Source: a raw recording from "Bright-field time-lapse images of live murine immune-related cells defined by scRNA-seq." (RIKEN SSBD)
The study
The depositors filmed single live mouse cells without labels, isolated each with an automated cell picker, and used single-cell RNA sequencing to assign its type. One set covers three cell lines (T cell, leukemia, hematopoietic progenitor), the other primary blood CD4+ T, CD8+ T and B cells.

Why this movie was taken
It is one of many recordings in a collection pairing each cell's bright-field appearance with its sequenced type; it was not chosen for a particular event. This cell was typed as the leukemia line, apparently imaged in a mixture of the three lines (inferred from the file name). Greyscale transmitted light, Nikon Ti2-E, 20x objective, one focal plane; brightness is optical contrast and depends on focus, not a reporter. 30 frames, 1 min apart, 0 to 29 min. The crop is 32 x 32 µm, enlarged 4x from 100 x 100 px (0.08 µm per pixel as shown), so fine detail is limited. It appears re-centred on the cell, so travel across the dish cannot be read. No treatment is recorded; medium, temperature and substrate are unknown.

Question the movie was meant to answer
What do the shape, outline and internal texture of this cell look like over 29 min, and do they change?

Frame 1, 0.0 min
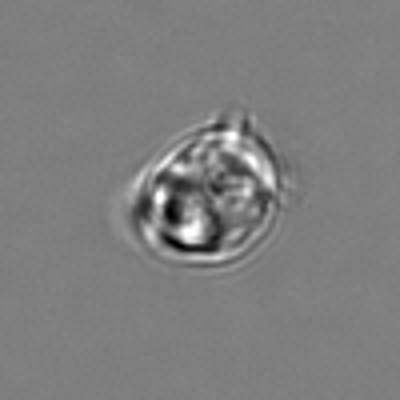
This is a single mouse leukemia cell, a transformed blood-cell type that in culture normally grows unanchored and divides repeatedly. Its parts are a large nucleus, a rim of cytoplasm holding mitochondria, vesicles and other organelles, and a plasma membrane backed by an actomyosin cortex. In such cells cortical tension generally rounds the body, while local actin polymerization or weakening of the cortex lets the surface push out as ruffles or blebs. Without a label, contrast comes from refractive-index differences and focus, so the recording can test how stable the cell's shape, outline and organelle arrangement are over half an hour, but not which molecules drive any change.

At the start the cell is about 12 µm across and has a continuous border, consistent with an intact membrane. It is not a perfect sphere: one side tapers to a blunt corner, and a small projection stands out from another part of the margin, so the cortex is probably not under uniform tension. A faint, blurred fringe extends 1–2 µm beyond the tapered side, so part of the cell may lie out of focus there and its full length may be underestimated. Whether the small projection is a bleb, a ruffle or attached material is unresolved. The interior is strongly heterogeneous, with a high-contrast body several micrometres wide beside the margin and finer granularity elsewhere. That body could be a vacuole, clustered organelles or part of the nucleus. No cleavage furrow or metaphase plate is evident, which makes interphase likely but not certain.

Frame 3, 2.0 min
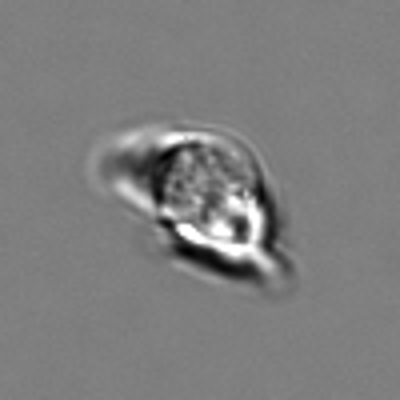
The cell is remodelling its whole surface within a minute or two, most likely by amoeboid deformation, in which local protrusion is coupled to cortical contraction. By 1 min it spans about 22 µm, up from about 12, with a smooth, organelle-poor lobe at one end, small frilled processes at the other and a waist between. The lobe lies on the side that carried the blurred fringe at the start, so part of this gain may be a hidden protrusion tipping into focus. By 2 min the waist is gone and the granular body has gathered into a rounder mass, with a blurred lobe on one side and a narrow tail opposite. The waist's disappearance argues against cytokinesis; a transient actomyosin constriction pushing cytoplasm along the cell would fit. The lobe could be an actin-driven pseudopod or a bleb. The long axis has also swung, so the cell has turned or repolarized, and re-centring hides which end leads.

The large high-contrast body at the start is not recognizable at 1 min, so it was probably a fold or thickness effect rather than a lasting vacuole. Instead, at 1 min the wider half held a single round dark spot about 1.5 µm across in an otherwise even area, perhaps a nucleolus in the nucleus or a vesicle; by 2 min coarser texture hides it.

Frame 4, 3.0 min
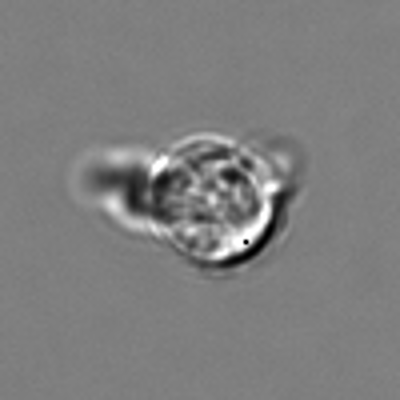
The cell is rounding its main body while keeping its polarity, probably because cortical tension has evened out around the body even as the protrusion at one end stays extended. The tapered end that ran into the tail at 2 min has drawn in, leaving a nearly circular body about 10 µm across. The blurred lobe persists and is at least as long as before, so end-to-end length stays near 19 µm. A bleb typically retracts within a minute or two, so this persistence slightly favours a pseudopod or a stabilized bleb. Its blur suggests that it lies outside the body's focal plane, not flat beside it.

A small soft process now sits opposite the lobe, farther round the margin than the old tail. Either the tail swung round and shortened, or it retracted and a new process formed; one-minute sampling cannot decide. The interior is coarser, with a curved inner contour that might be the nuclear edge, though a focus shift could reveal it too. The tiny dark dot in the brightest rim is probably pixel overflow, not an organelle.

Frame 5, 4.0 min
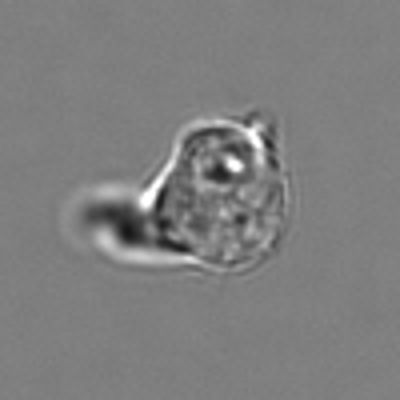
The cell's rounding was brief: its body is deforming again while the polarity set by the lobe holds, probably because cortical tension has become uneven and cytoplasm is being pushed into a new bulge. The nearly circular body is now pear-shaped, about 12 by 10.5 µm, with a narrower dome on one side. A straight border runs from this dome to the base of the lobe, as expected for a surface pulled taut between two bulges.

The lobe has stayed out for a third consecutive frame at an unchanged length of about 7 µm, with a broad base continuous with the body. This further weakens a simple bleb, but a trailing uropod now deserves consideration alongside a pseudopod. The small process opposite has become more compact and lies closer to the margin.

Inside the dome, a paired bright and dark structure 2–3 µm across could be a vacuole, clustered organelles or a surface fold. The curved contour seen at 3 min is no longer recognizable, which weakens its reading as the nuclear edge, although shape and focus changed together.

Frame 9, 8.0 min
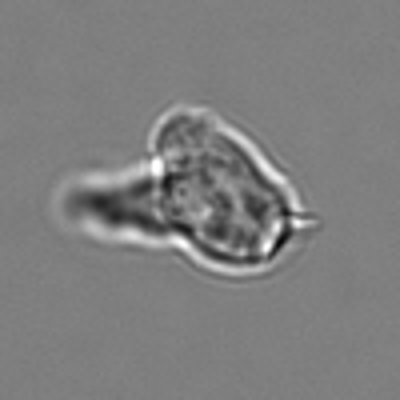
The cell is cycling through stretching and rounding while one protrusion endures and the opposite margin keeps rebuilding itself, as expected for a polarized amoeboid cell with a restless front and a stable rear. The blurred lobe has now persisted for seven consecutive frames, making a simple bleb unlikely. It was long and stepped at 5 min, merged into a tapered body at 6 min, joined by a distinct neck at 7 min, and about 7 µm long with a broader base at 8 min. This reversible neck again fits local contraction pushing cytoplasm between compartments.

Opposite the lobe, a pointed process gave way to a soft lobe, then small frills displaced to one side; the cell now has a thin spike there and a granular dome beside the lobe's base. The dome could be a new pseudopod. This turnover favours a uropod, but hidden travel keeps a leading pseudopod possible. The lobe's axis has swung sharply since 7 min, so the lobe pivoted or the whole cell turned.

The dome structure from 4 min was gone by 5 min, so it was probably a fold or a brief focal effect.

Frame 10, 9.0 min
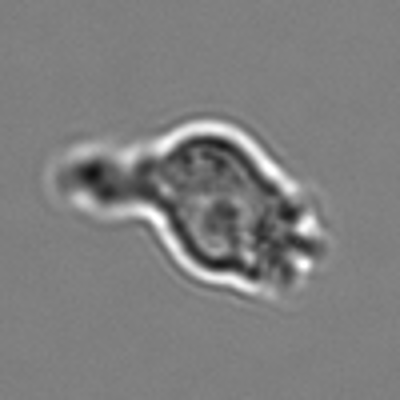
The cell has re-elongated along one axis and strengthened its polarity, probably because actin-driven protrusion is concentrating at the margin opposite the lobe while contraction narrows the lobe's base. The lone spike has given way to a cluster of short, frilled processes spanning several micrometres, and end-to-end length has grown from about 21 to 23 µm. The granular dome beside the lobe has merged into a smooth flank, so it was a passing bulge rather than a lasting new pseudopod.

The lobe persists for an eighth frame, now a rounded knob on a neck about 3 µm wide. A necked knob opposite a ruffling edge resembles the uropod of migrating leukocytes, which strengthens that reading, but direction of travel remains hidden. The arrangement also recalls 1 min, suggesting that the cell returns to this extended form.

A dark patch within a paler central area might be a nucleolus in the nucleus, but the thicker border contrast suggests a focus shift, so its appearance may not mean internal rearrangement.

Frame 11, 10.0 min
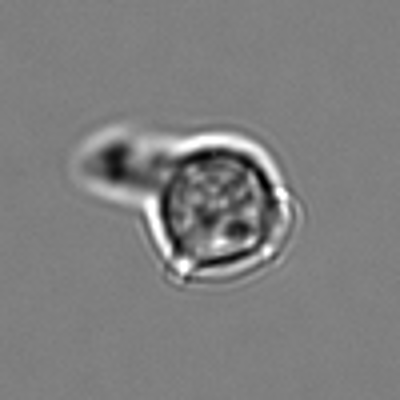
The cell has withdrawn its frilled edge and rounded its body again while keeping the lobe, probably because protrusion collapsed there and cortical tension pulled the cytoplasm into a compact mass. Within one minute its end-to-end length has fallen from about 23 to 18 µm, and the body is now roughly 11 µm across. The lobe, in its ninth consecutive frame, still joins the body through a neck about as narrow as a minute ago, so whatever constricts its base, perhaps a band of contractile cortex, did not visibly relax as the front collapsed. The two ends therefore change independently, which fits a stable rear and a restless front. Rounding beside a lasting lobe repeats the 3 min form, supporting reversible cycling.

The rounding is uneven: compact bright points mark corners of the margin, with nearly straight borders between some of them. These might be remnants of the frills, or small adhesions or spikes holding the membrane while it is drawn in.

The interior is coarser, with a dark spot about 2 µm wide near the margin opposite the lobe. It could be a vacuole, organelle cluster or the earlier dark patch displaced, but changing focus leaves its identity open.

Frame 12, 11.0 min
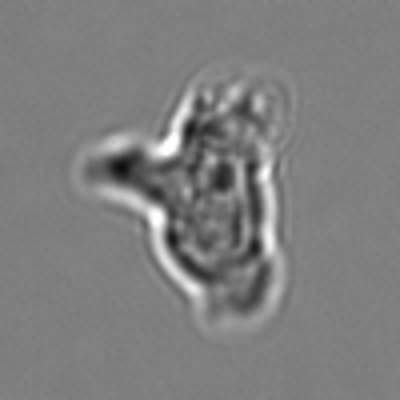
The cell has abandoned its compact form and is protruding along a second axis, probably because actin assembly and cortical weakening now act at several sites at once. Within a minute the 11 µm body has stretched to roughly 19 µm, with a fan of short, finger-like processes at one end and a smooth, organelle-poor bulge opposite. The old lobe survives for a tenth frame and points much as before, but now tapers from a broad, triangular base between these two ends.

Having three protrusions breaks the simple front-and-rear arrangement, which weakens my uropod reading. The frills may mark a new front and the smooth bulge a new rear, or the sites may be competing before one axis wins; the bulge could also be a bleb.

An elongated inner contour runs along the far flank, with a dark spot about 2 µm wide inside it. This could be the nucleus and a nucleolus, the nucleus stretching with the body, although a membrane fold and a vacuole could look similar.

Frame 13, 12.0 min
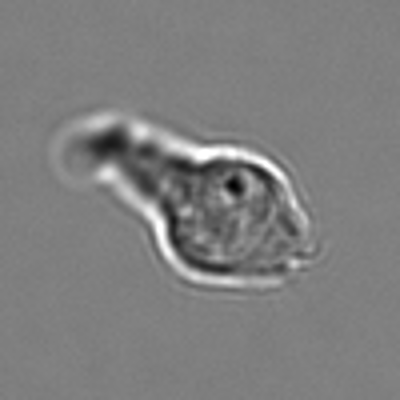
The cell has abandoned its second axis and returned to a single polarity, probably because cortical tension overcame the two new protrusions and pushed cytoplasm back into the body and old lobe. The finger-like fan and the smooth bulge have both withdrawn within a minute, leaving a body about 11 µm across. The lobe, in its eleventh frame, has extended to about 10 µm with a rounded, blurred tip, so the whole cell again spans roughly 23 µm. If the sites were competing at 11 min, the older axis won, which restores some support for the uropod reading. A few fine processes now sit opposite the lobe; they could be new, or a remnant of the fan if the body turned.

The dark spot persists, smaller and sharper at about 1.5 µm, inside a rounded area with a faint curved border. This suits a nucleolus in a nucleus that has rounded with the body, but its bright fringe also fits a vacuole or droplet coming into focus.

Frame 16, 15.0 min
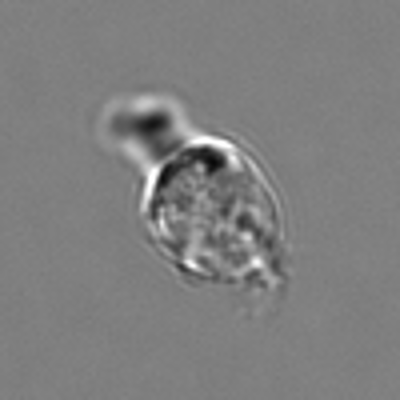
The cell has run another rounding-and-protrusion cycle around its lasting lobe, probably as cortical contraction gathered the body and actin assembly then resumed at the opposite margin. By 13 min the body was nearly circular and the fine processes had narrowed to a straight, paired spike. By 14 min the spike was gone and the lobe had shortened. Now the body is egg-shaped, about 12.5 by 10 µm, with frills again opposite the lobe. Their repeated return there after collapse strengthens the case for a restless front and a uropod-like lobe, now in its fourteenth frame, although travel remains hidden.

The thick border survives mainly beside the lobe, while the flanks have a thin, doubled edge. The frilled side may have spread and flattened, leaving the rear thicker, but tilt or refocusing could look similar. The dark crescent at the lobe's base could be crowded organelles or a steep surface.

The sharp spot from 12 min was unrecognizable by 13 min, so it cannot support the nucleolus reading.

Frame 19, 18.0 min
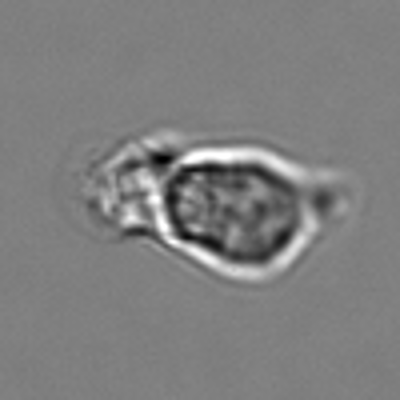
The cell has apparently reversed its polarity, probably because actin assembly moved to the margin beside the old lobe while contraction narrowed the former front. At 16 min a smooth dome bulged beside the lobe as the frills remained at the other end. By 17 min the frills had drawn in, the cell had stretched into a wedge about 21 µm long and the lobe lay shorter against its flank. Now a frilled, coarsely textured protrusion about 6 µm long occupies the lobe's end, with a small blurred knob opposite. This stepwise exchange favours repolarization over a simple half-turn, though one-minute sampling cannot exclude rotation.

The lobe lasted through a sixteenth frame at 17 min, but only a possible remnant survives beside the new frills, so my reading of it as a stable rear or uropod was too strong. The knob may be a new rear.

The body has regathered to about 12.5 by 10.5 µm, with a thick border beside the sharper protrusion, suggesting a taller body and a thinner extension, unless focus differs.

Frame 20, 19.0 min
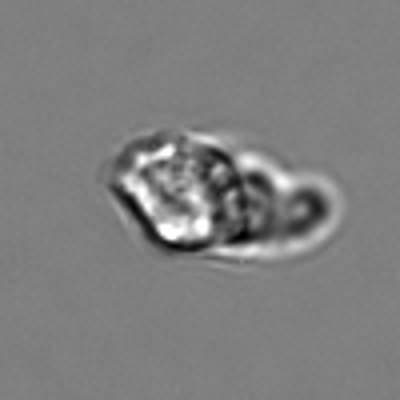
The cell has withdrawn its frilled front and lengthened its opposite end, probably because actin support at the front failed while contraction or pressure pushed cytoplasm into the rear; an alternative is that contents flowed into the frilled extension. Within a minute the frills, about 6 µm long, are gone and a broad granular compartment about 10 µm across lies on that side, while the knob opposite has become a tapered tail about 8 µm long ending in a rounded tip about 4 µm wide. The compartment is about as large as the compact body was at 18 min, so it may simply be that body with the frills drawn in. In the other reading, the body drained into the front, as amoeboid cells can do when rear contraction drives cytoplasm forward. Re-centring removes the fixed reference that would decide between them. End-to-end length has fallen from about 22 to 19 µm.

The opposite end now carries the smooth, rounded extension, so the reversed arrangement holds for a second frame and the tail is a candidate uropod, although travel is hidden. The possible old-lobe remnant has no clear counterpart, and may have been absorbed or lost in the blur.

A dark, curved boundary separates the compartments; it could be a contractile constriction, the nuclear edge or a surface step. Edge contrast is opposite in the compartment and the tail, suggesting they lie at different heights, so tilting may exaggerate any apparent transfer.

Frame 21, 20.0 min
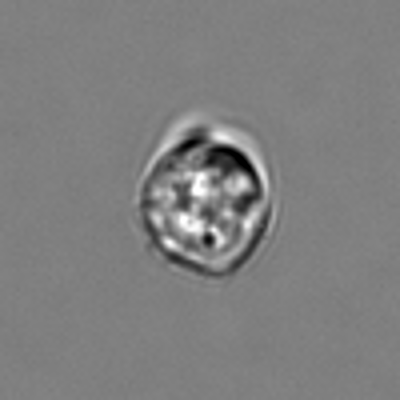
The cell has given up its two-compartment form and gathered into one compact body, probably because the rear contracted and was drawn in while protrusion stopped at the front, letting cortical tension round the whole surface. Within a minute its length has fallen from about 19 to 12 µm, and the tapered rear and knob are gone. Unlike earlier rounding, this leaves no obvious lobe, only a low, blurred cap on one side and a blunt corner opposite. Polarity has therefore weakened or been lost, and the knob was too short-lived to support my uropod reading. The cell could instead have tipped, hiding a protrusion above or below focus; the blurred cap keeps that possible.

The boundary between compartments has disappeared, so a reversible constriction or surface step fits better than a lasting partition. Coarse granules now fill the body, with a sharp dark spot about 1.2 µm wide near the blunt corner, perhaps a vesicle or droplet coming into focus.

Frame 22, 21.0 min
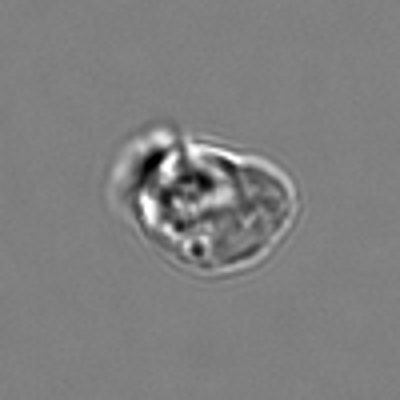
The cell has broken its compact form and pushed out one side, probably because the cortex yielded there and actin assembly or internal pressure drove cytoplasm into a broad bulge. Within a minute the body has become egg-shaped, about 13 by 10.5 µm, and a smooth-edged, finely textured bulge now fills one half while coarse, high-contrast contents crowd the other. Its weak contrast and thin border suggest a flatter region, either a spreading pseudopod or a large bleb already refilled with cytoplasm; a single frame cannot show whether it will become a lasting front. A dark, curved boundary again separates the halves, as at 19 min; a surface step or the nuclear edge would fit.

The blurred cap has thickened to about 2 µm and lies roughly opposite the bulge, with a short, thin process at its edge, so the 20 min cell probably still had a protrusion out of focus, and its polarity was hidden as much as lost. The cap or the whole cell has turned since then.

The sharp dark spot, probably the same one, persists beside the margin with a bright ring, which favours a vesicle or droplet.

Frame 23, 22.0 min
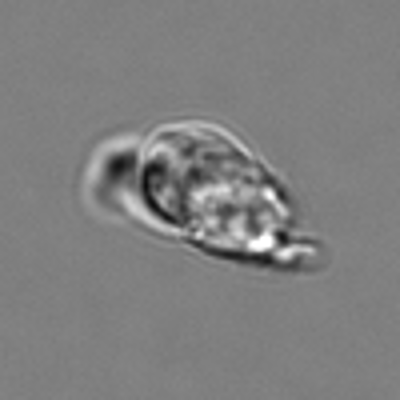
The cell has abandoned the broad bulge and re-elongated into a lobe, body and narrow tail, probably because contraction squeezed its former bulge side while cytoplasm was pushed into the lobe. Within a minute total length has grown from about 15 to 21 µm. The blurred cap has become a rounded lobe about 5 µm long, and a tapered, high-contrast process about 4 µm long now occupies the opposite end. This supports my suspicion that a lobe survived out of focus, although the cell could have tilted to reveal it. The lobe points within about 30° of its direction at 9–14 min, so the arrangement of 18–19 min, if it was a true reversal, lasted only a few minutes and the older axis has returned. Which end leads remains hidden.

The bulge lasted a single frame, too brief to count as an established front. A thin, smooth margin now lies beside the lobe and the bright, coarse contents toward the tail, so the body either redistributed its contents or turned. The ringed spot is no longer identifiable; a dark spot at the tail's base might be it, displaced.

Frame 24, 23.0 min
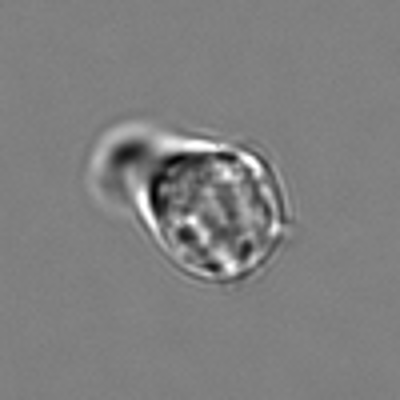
The cell has withdrawn its tail and rounded its body while keeping the lobe, probably because the tail's protrusion lost its actin support and cortical tension drew that end back in. Within a minute total length has fallen from about 21 to 17 µm, leaving a body about 11 µm across with a smooth, nearly even border. Only a tiny point on the margin opposite the lobe might mark the old tail. This repeats the pattern seen at 3 and 10 min, in which one end collapses while the other persists.

The lobe remains about 5 µm long and blurred, but the body's flanks now taper smoothly into it, showing a broad connection instead of a neck. Cytoplasm could pass freely through such a base, although a tilt might also broaden it.

Three dark spots, each 1–2 µm across, lie near the far margin, perhaps vesicles, droplets or organelle clusters. With several alike, my matching of the spot between 20 and 21 min is less secure.

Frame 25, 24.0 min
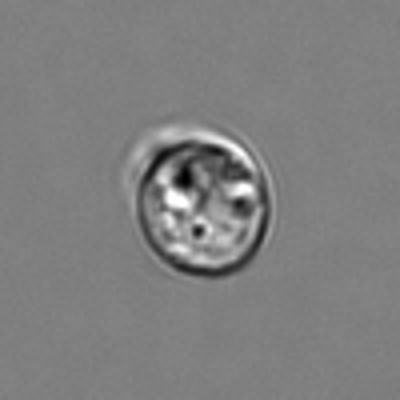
The cell has returned to a nearly circular form with no obvious polarity, either because cortical tension drew the lobe into the body or because the cell tipped and carried the lobe out of focus. Within a minute its length has fallen from about 17 to 12 µm, the tiny point on the margin has gone, and only a faint blurred cap, 1–2 µm deep, remains on the lobe's side. This closely repeats 20 min, when a similar cap preceded a visible lobe two minutes later, so a hidden lobe is a serious possibility. The body's steady width of about 11 µm cannot decide, because absorbing so small a lobe would barely enlarge it.

Inside, two bright-and-dark pairs and a ringed dark spot about 1 µm wide now stand out, probably vesicles, droplets or organelle clusters. The border has also turned dark nearly all round, indicating a focus or height change, so these bodies need not be new or rearranged.

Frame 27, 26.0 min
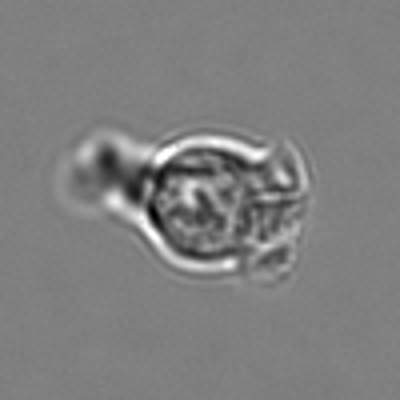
The cell has rebuilt a strongly polarized form from its round state, probably by assembling branched actin along a broad front while cortical contraction holds the body compact. At 25 min the smooth outline broke up: a thin veil spread along one flank, the cap thickened and a small blurred process emerged elsewhere. By 26 min that process had gone, and a ridged, veil-like front about 5 µm deep and 11 µm wide had formed, probably from the flank veil. The thick border stops abruptly where it begins, so the front is probably a flatter, ruffling lamella.

Opposite it, the blurred lobe is about 7 µm long on a narrowed base, and total length has risen from 12 to 20 µm. It reappeared on the cap's side, supporting a hidden lobe at 24 min, though renewed extension is possible. The arrangement recalls 9 min and restores some support for a uropod, but travel remains hidden.

The dark spots have given way to finer texture, probably through changed height or focus as much as organelle movement.

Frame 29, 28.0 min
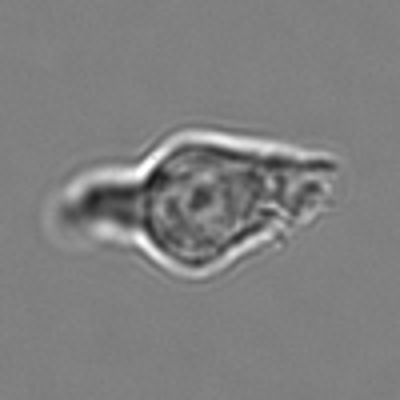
The cell has kept its polarity and drawn out along one axis, probably as actin assembly concentrates in a narrower front while contraction tightens the body behind it. By 27 min the broad veil had collapsed to a tuft about 5 µm wide and the body had become egg-shaped, with length still near 19 µm. By 28 min the cell had stretched to about 22 µm: the flanks converge on a ragged, pointed front, one edged by a straight ridge that could be bundled actin or folded membrane. The lobe persists and has straightened into a near-cylinder in line with that front. This again resembles a uropod, though its direction of travel is hidden.

A rounded contour now fills much of the body around a dark spot nearly 2 µm wide, suggesting a nucleus and nucleolus held there while cytoplasm fills the extensions. Paired dark spots at 27 min differed, however, and defocus can produce similar rings. The body's smooth wall at the lobe's base could be the nuclear edge or a height step.

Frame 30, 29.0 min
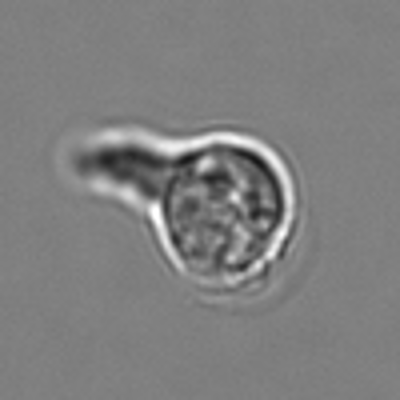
The cell has withdrawn its pointed front and rounded its body while keeping the lobe, probably because actin support at the front failed and cortical tension drew that cytoplasm back. Within a minute its length has fallen from about 22 to 19 µm, leaving a body about 11 by 12 µm. Only a low, irregular fringe, 1–2 µm deep, remains roughly opposite the lobe, perhaps the collapsed front or the start of a new one. The lobe, about 8 µm long, now bends away from the body's axis, so it pivoted or the body turned beneath it.

Coarse granules have replaced the centred dark spot and rounded contour, weakening my nucleus and nucleolus reading at 28 min, although focus may have changed. The dark wall at the lobe's base persists and still fits a nuclear edge or height step.

Over 29 min the cell has repeatedly stretched and rounded without visible division or lasting loss of its border. Reversible amoeboid remodelling explains this best; whether it migrated remains unknown.

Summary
This leukemia cell kept reshaping itself, probably through local actin-driven protrusion working against contraction of the actomyosin cortex; neither was labelled. It began about 12 µm across, perhaps with one end out of focus, and spanned 22 µm by 1 min. By 3 min its body had rounded beside a smooth, blurred lobe. Until about 17 min the lobe endured while frills and spikes opposite it formed and collapsed, with elongation at 9 min, rounding at 10 min and a brief third protrusion at 11 min. At 18 min a frilled protrusion occupied the lobe's end and a knob the other; by 19 min the frills were gone and the knob had become a tail. This suggests a brief reversal of polarity, although rotation or tilt could look similar. The cell was compact at 20 and 24 min, perhaps with a lobe hidden out of focus, and showed a lobe and tail at 22 min, with the lobe back near its old direction. A veil-like front formed by 26 min, sharpened by 28 min and withdrew by 29 min, leaving a round body with an 8 µm lobe. No division or lasting loss of the border was seen.

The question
The movie answers the question clearly for overall shape, partly for outline and poorly for internal texture. Shape changes repeatedly and reversibly, between compact forms (0, 20, 24 min) and extended ones (1, 9, 22, 28 min). All three compact forms carry a blurred fringe or cap, so some of the apparent rounding may be tipping. The outline stays continuous but alternates among smooth, frilled, spiked and lobed margins (9, 18, 29 min). Its thickness and contrast also change, partly through height or focus. The interior is always heterogeneous, shifting between coarse and fine granularity. A round dark spot 1.5–2 µm wide appears in several extended forms (1, 11, 28 min) and might be a nucleolus, but no spot or contour could be followed reliably, so organelle movement and the nucleus remain unresolved. In three other recordings typed as this line, one cell also keeps a blurred knob opposite a frilled edge for many minutes, one reshapes with several frilled processes and no such lasting knob, and one stays nearly round with small, brief protrusions. The behaviour is therefore shared but not uniform.

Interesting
1. The smooth lobe outlasts the opposite frills and, from 21 min, points within the same broad sector as at 9–17 min. This could mean a uropod and a remembered polarity axis. Confidence is high for persistence before 17 min, moderate for the return of the axis, and low for uropod identity or memory. In T cells the uropod concentrates CD44 linked to the cortex by ezrin-family proteins (PMC2808253), so uncropped tracking with labelled ezrin, CD44 and myosin II would test both. Such shape changes need not mean travel: some B-cell lymphoma lines protrude vigorously yet oscillate about one spot (PMC9763939).

2. The front often collapses within a minute as the body rounds (10, 12, 23, 29 min), while the lobe stays out; at 10 min its neck kept its width. Competition between protrusion and cortical tension, confined to one end, could explain this. Confidence is high for the shape change, moderate for the mechanism. Imaging F-actin and myosin every few seconds, with Arp2/3 or ROCK inhibition, would test it.

3. At 16–19 min the cell's ends seem to exchange roles for a few minutes. At 19 min either contents flowed into the new protrusion, or the frills were drawn back while the opposite knob lengthened; the granular compartment is about the size of the earlier body, so the second is at least as likely. Confidence in a true reversal is low to moderate, because turning or tilting could mimic it. Fast three-dimensional imaging with nuclear, membrane and mitochondrial labels would distinguish these.

